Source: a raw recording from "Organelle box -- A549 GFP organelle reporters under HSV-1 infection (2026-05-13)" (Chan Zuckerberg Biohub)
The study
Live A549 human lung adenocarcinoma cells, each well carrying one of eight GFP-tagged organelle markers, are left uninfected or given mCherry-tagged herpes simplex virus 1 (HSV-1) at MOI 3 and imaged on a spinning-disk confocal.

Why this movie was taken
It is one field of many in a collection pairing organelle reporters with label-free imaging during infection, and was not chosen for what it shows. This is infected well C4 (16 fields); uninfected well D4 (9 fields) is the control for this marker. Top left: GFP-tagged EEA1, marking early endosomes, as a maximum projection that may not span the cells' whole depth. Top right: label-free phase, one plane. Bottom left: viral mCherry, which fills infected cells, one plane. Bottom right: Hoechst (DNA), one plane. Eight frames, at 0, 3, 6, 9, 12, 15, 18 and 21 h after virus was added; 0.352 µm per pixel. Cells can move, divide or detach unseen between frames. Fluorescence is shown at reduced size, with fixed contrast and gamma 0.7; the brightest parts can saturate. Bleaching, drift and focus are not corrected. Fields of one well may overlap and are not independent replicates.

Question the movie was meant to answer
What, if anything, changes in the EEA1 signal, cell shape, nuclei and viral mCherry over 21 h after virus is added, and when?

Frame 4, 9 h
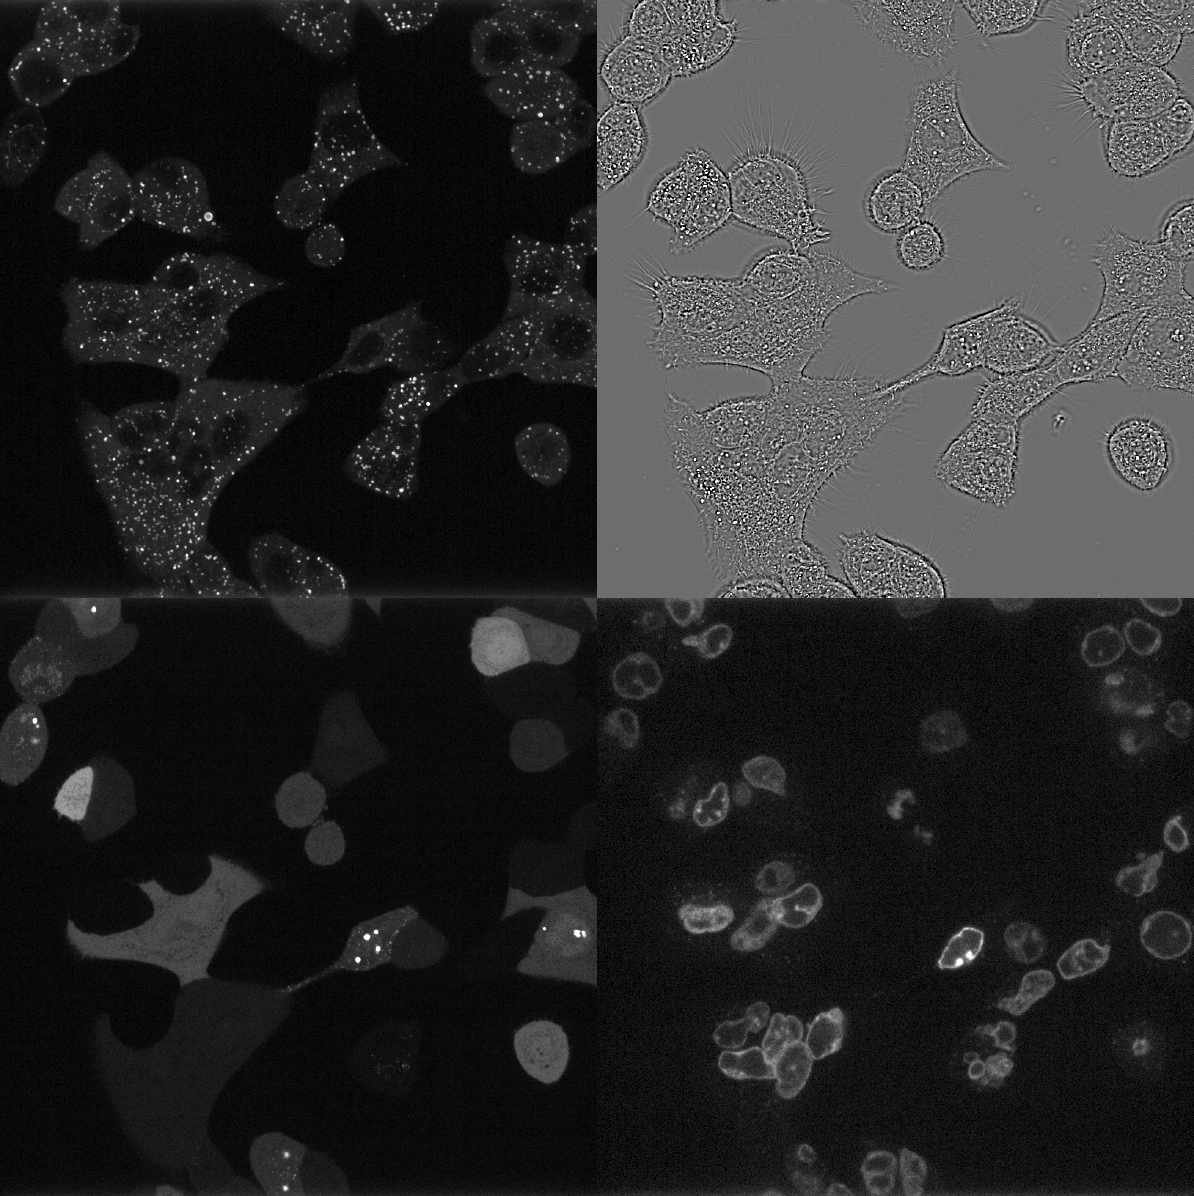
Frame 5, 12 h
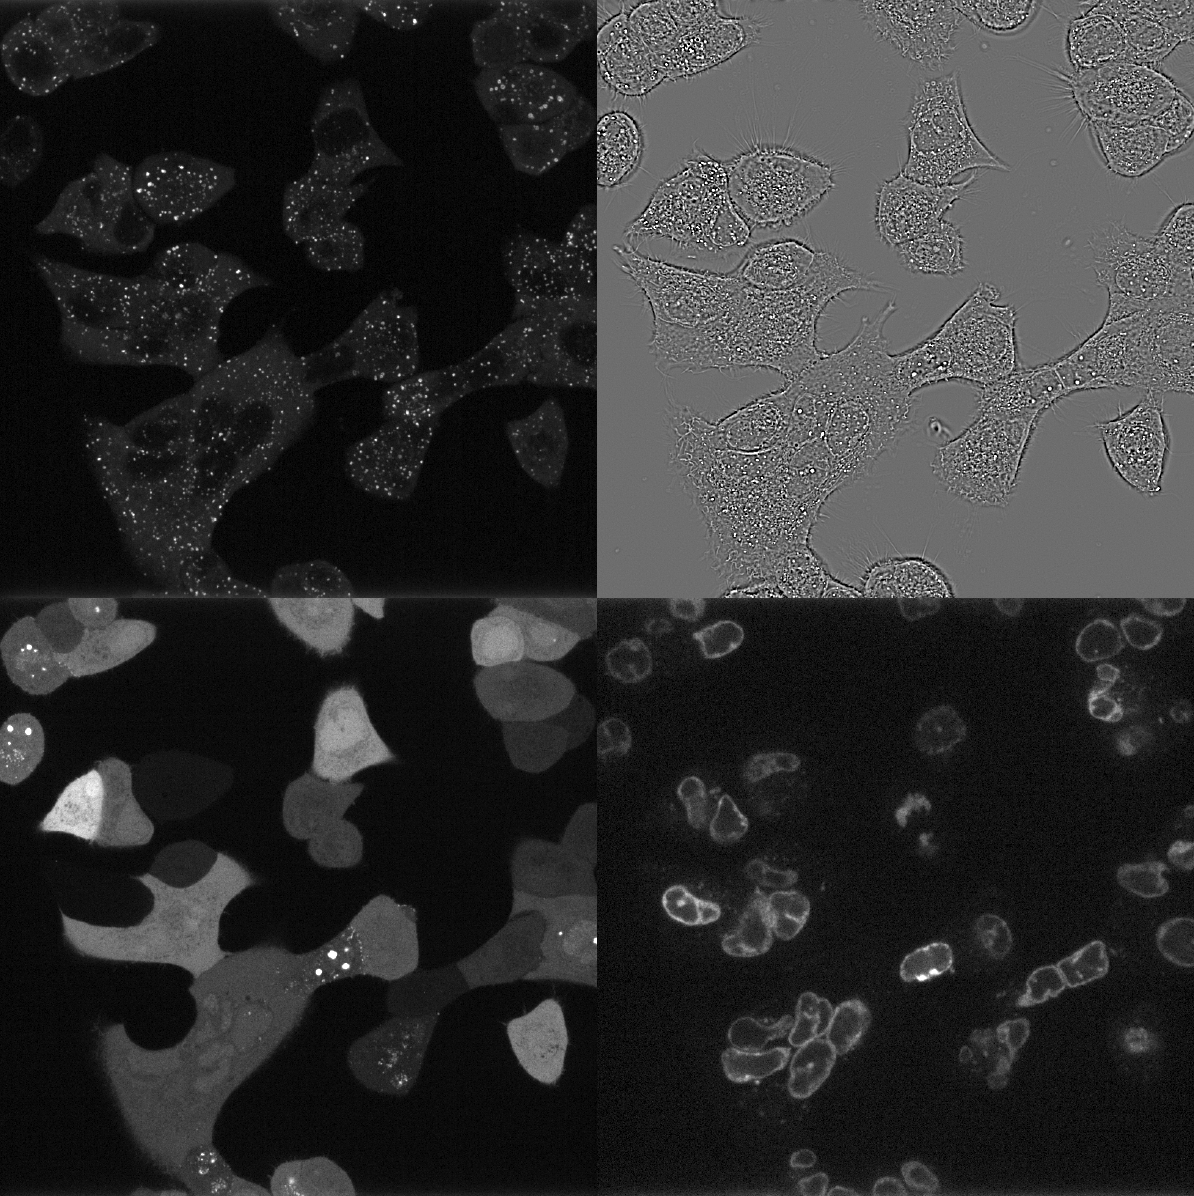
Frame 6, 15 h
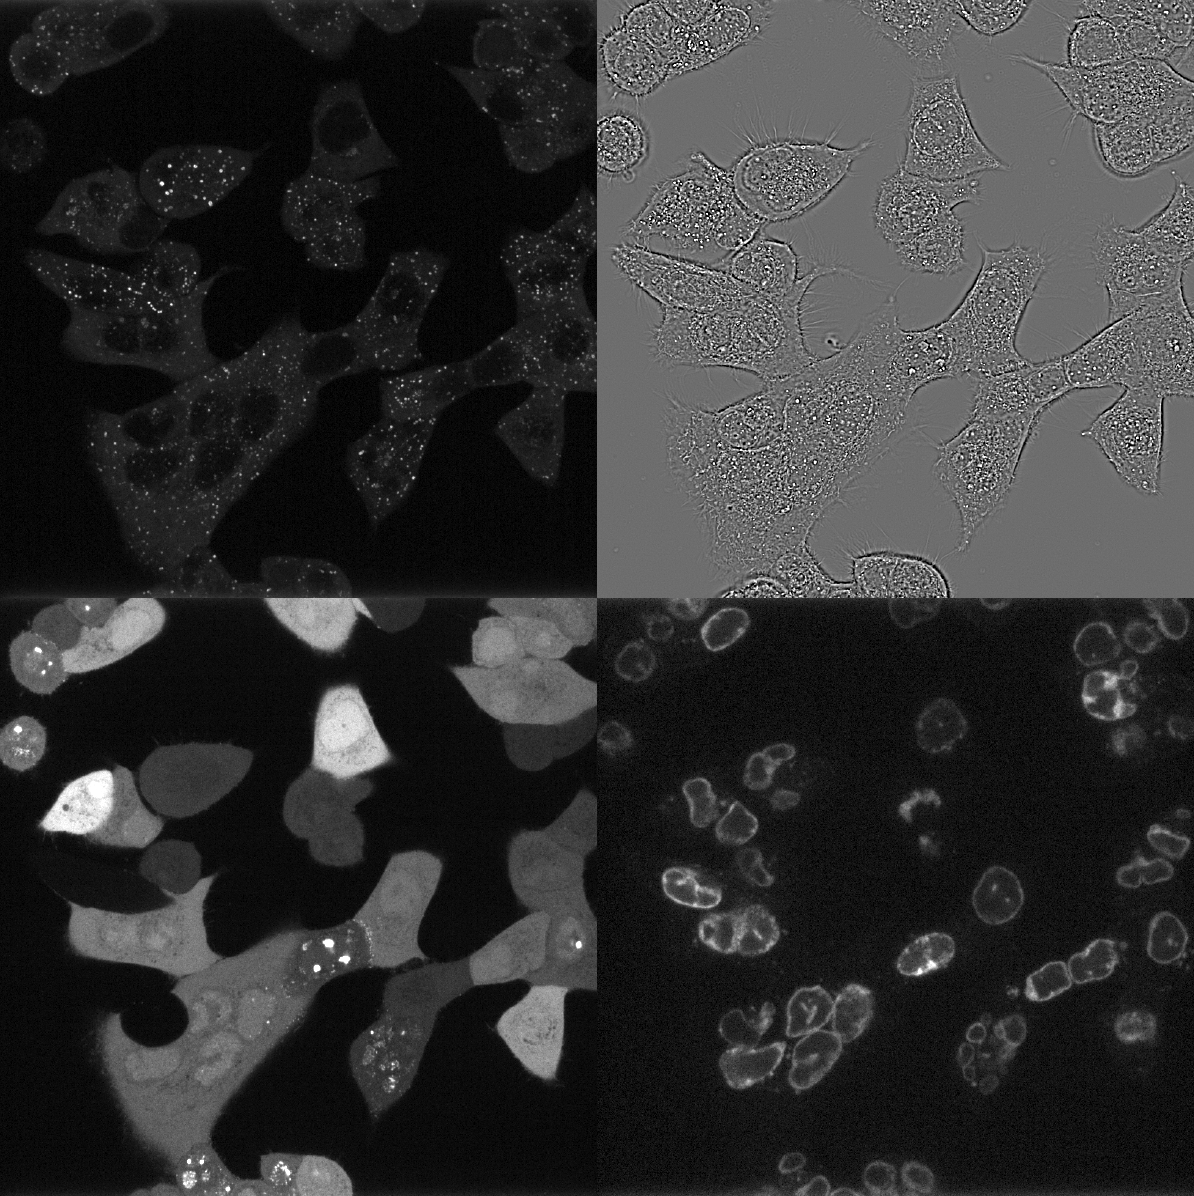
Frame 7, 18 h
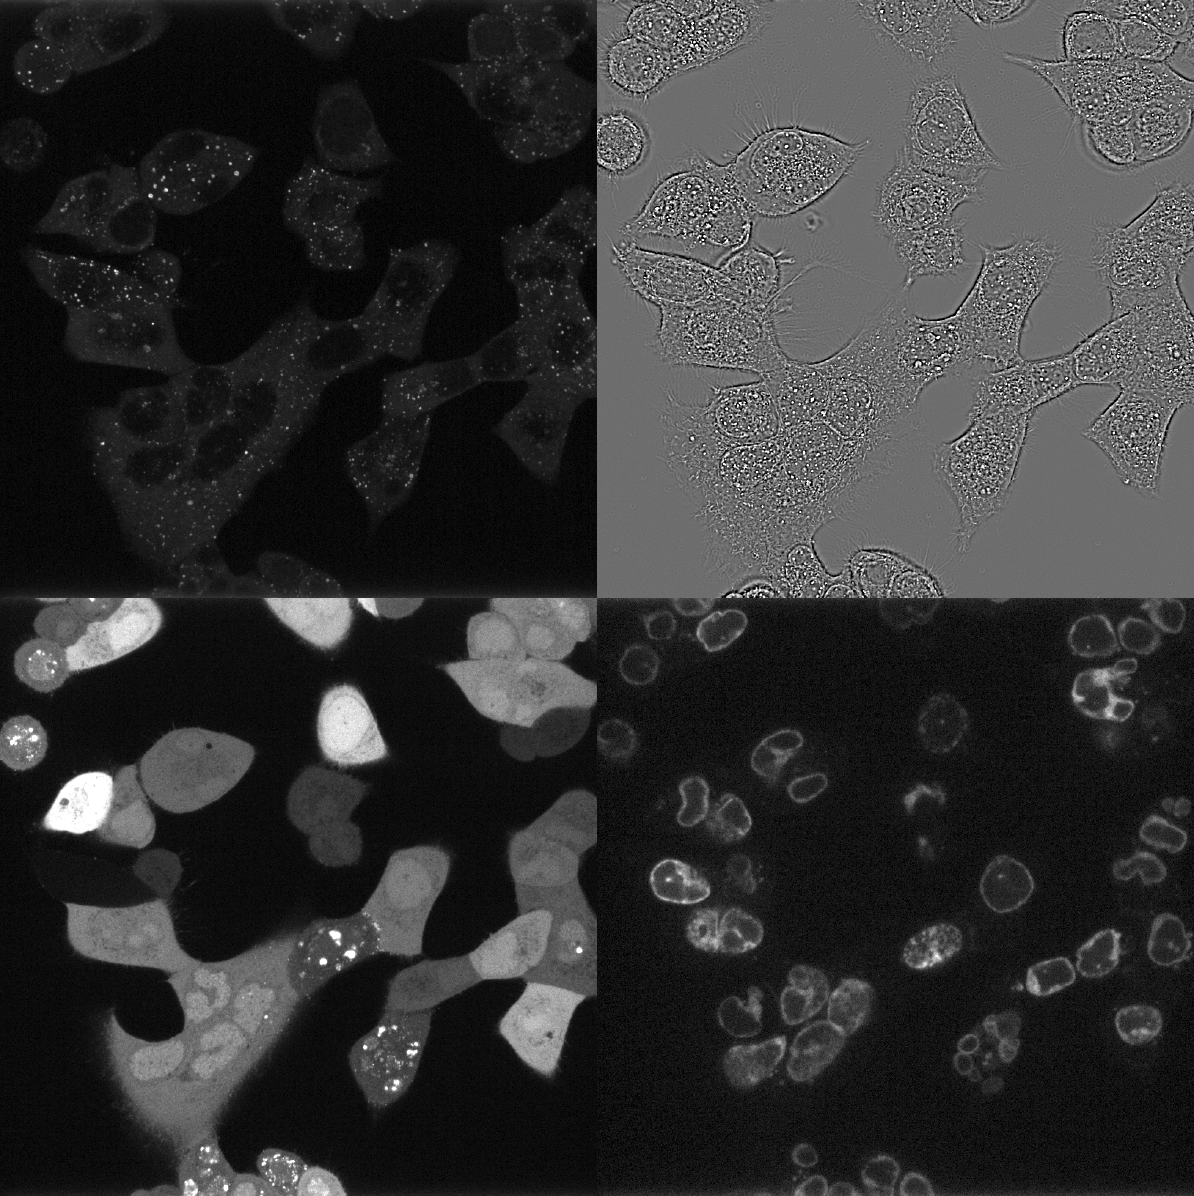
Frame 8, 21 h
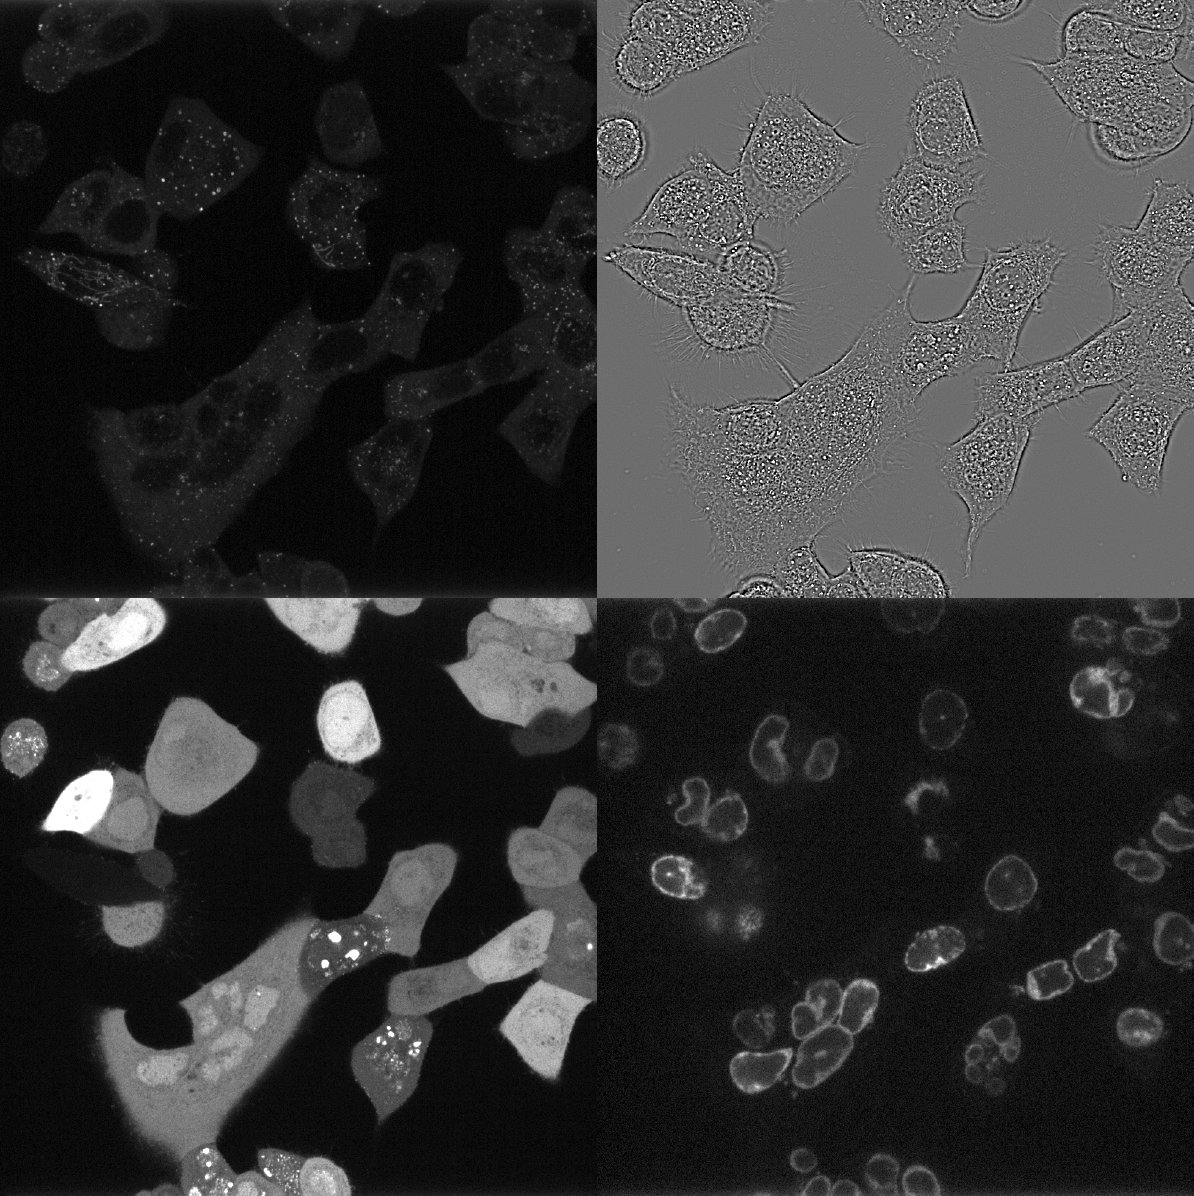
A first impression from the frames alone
EEA1 compartment becomes a branching linear network in a reporter-silent cell. Seen: mostly separate EEA1 puncta at 18 h are fine branching lines around the nucleus and along the cell axis at 21 h, in a culture where most other cells are losing EEA1. The clearest case has almost no mCherry. Known: EEA1 normally sits on discrete vesicles, and impaired endosomal fission can tubulate endosomes. Inference: tubulated endosomes, or endosomes aligned on bundled microtubules, in a cell that is silently or abortively infected or stressed. Membrane folding is less likely because phase shows no matching folds. One clear cell at one time point limits confidence.

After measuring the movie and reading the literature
Early-endosome marker forms threads in few cells
In two virus-infected lung cells at 21 hours, and briefly in a third at 9 hours, a marker that normally sits on separate dots lay along thin curving threads; what the threads are made of, and whether the virus causes them, is untested.

First, what could not be tested: no tubulin, membrane or cargo label, no native z-stack, no faster imaging, and no sparse uninfected cells. The identity of the threads and any role of the virus therefore remain inference.

What is seen is real but rare. EEA1 normally marks separate vesicles, as nearly every cell here shows. In the main field one cell, followed from 9 to 21 h by its neighbours and notched nucleus, holds only puncta through 18 h and at 21 h is threaded by smooth, curving, branching lines. A second cell has a local patch of converging threads at 21 h. A third, which I added, has one long thread at 9 h that is gone at 12 h. The count is 2 cells at 21 h and 1 at 9 h, in 1 of 4 infected fields of one well, and none seen in 2 uninfected fields. Uninfected cells are dense with puncta that could hide threads, and other infected fields were inspected only at 15-21 h, so a link to infection is not established.

In the first cell the share of starting points with an unbroken ~30-pixel path rose from 0.12 to 0.89; three other infected fields score 0.05-0.09 at 21 h. These points are not independent. Bright punctate peaks fell by almost half. Against a simple dots-to-threads conversion, total GFP rose 21% and local maxima rose from 45 to 71. Two cruder whole-field line counts fell at 21 h, and continuity scores are high in dense controls for trivial reasons.

Could processing make it? The GFP is a maximum projection at reduced size, which can align puncta from different depths or flatten folds. Smooth branching lines in a cell with few puncta make chance alignment unlikely, but folds or overlap are not excluded without the stack. Saturation is not involved.

The first reader's 'silent' cell has weak, slowly rising mCherry, partly neighbour haze, and rim-displaced chromatin like its infected neighbours; the second cell is plainly mCherry-positive. Silent or abortive infection is thus disfavoured.

Tubulated EEA1 membrane is the leading reading (about 45%); EEA1 or unresolved vesicles on bundled cytoskeleton is close behind (about 33%), since HSV-1 is reported to bundle microtubules.

The nearest opened paper shows long transferrin-receptor tubules in HSV-1-infected cells lacking CHMP4C; endocytic wrapping tubules are known by EM. What remains new is EEA1 on threads without depletion. The key 2012 paper could not be opened. The dataset has no paper.

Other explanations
1. EEA1 reporter, or unresolved vesicles, coating bundled microtubules or vimentin, with no tubular membrane. For: perinuclear course; HSV-1 is reported to make thick microtubule bundles around the juxtanuclear region; total GFP up, puncta remain. Against: branching, hooked lines; only a patch in cell B. About 33%.
2. Membrane folds, retraction fibres or overlap of cells, flattened by maximum projection. For: one line of cell A continues toward retraction fibres. Against: lines cross the nuclear region with no matching phase relief, though phase is one plane. About 11%.
3. Another compartment, autofluorescence or a dying cell. Against: no such lines in Hoechst or mCherry (single planes) and cell A is intact in phase. About 7%.
4. Technical: chance alignment of puncta in projection, motion streaks, contaminating MAP4-GFP cell. Chance alignment is disfavoured by smooth lines and the jump 0.12 to 0.89; a MAP4 cell by tracking the same punctate cell; streaks by loops and unaffected neighbours. About 4%.
Separate question, infection state: 'silent or abortive' is disfavoured for cell A (infected-type chromatin, weak rising mCherry) and wrong for cell B (mCherry-positive). Stress or spontaneous tubulation unrelated to the virus is not excluded.

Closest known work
Nearest opened: PMC8262985. CHMP4C-depleted, HSV-1-infected HeLa cells; about 25% have long thin transferrin-receptor tubules from the MTOC, supported by HRP-transferrin EM. Same: HSV-1 and long endocytic tubules. Differs: fission factor depleted, recycling marker, fixed cells. Left as new: EEA1 itself on threads, live, without depletion, in three cells, nature unproven.
PMC6206470 (opened): BoHV-1 capsids wrapped in HRP-labelled endocytic tubules, citing Hollinshead 2012 for HSV-1. Differs: EM-scale tubules, not EEA1 threads.
PMC7948757 (opened): HSV-1 time-stamped imaging; Rab4/EEA1 endosomes cluster near the nucleus, later spread; microtubules bundle. Differs: passages read describe clustering, not threads.
PMC5179261 (opened): spastin or IST1 loss increases endosomal tubulation, uninfected.
PMC3492727 (Hollinshead 2012): could not be opened.
Abstracts only: PMC11445146, PMC11760598 (cytomegalovirus, Rab10/early endosome tubulation), PMC8219167 (C. elegans, EEA-1 opposes recycling tubules).

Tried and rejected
Straight-ridge minimum filter: misses the dim wavy lines, dominated by puncta; its count fell at 21 h. Skeleton length with uniformity: false positives in dense controls; its count also fell at 21 h. Scripts in checks gave no output. Minimum-cost path continuity finds the visible case and is used only within cell A over time and among the sparse late infected fields; it cannot compare with controls. Reporter-silent reading weakened by halo profiles and chromatin. Right-island line rejected as beaded.

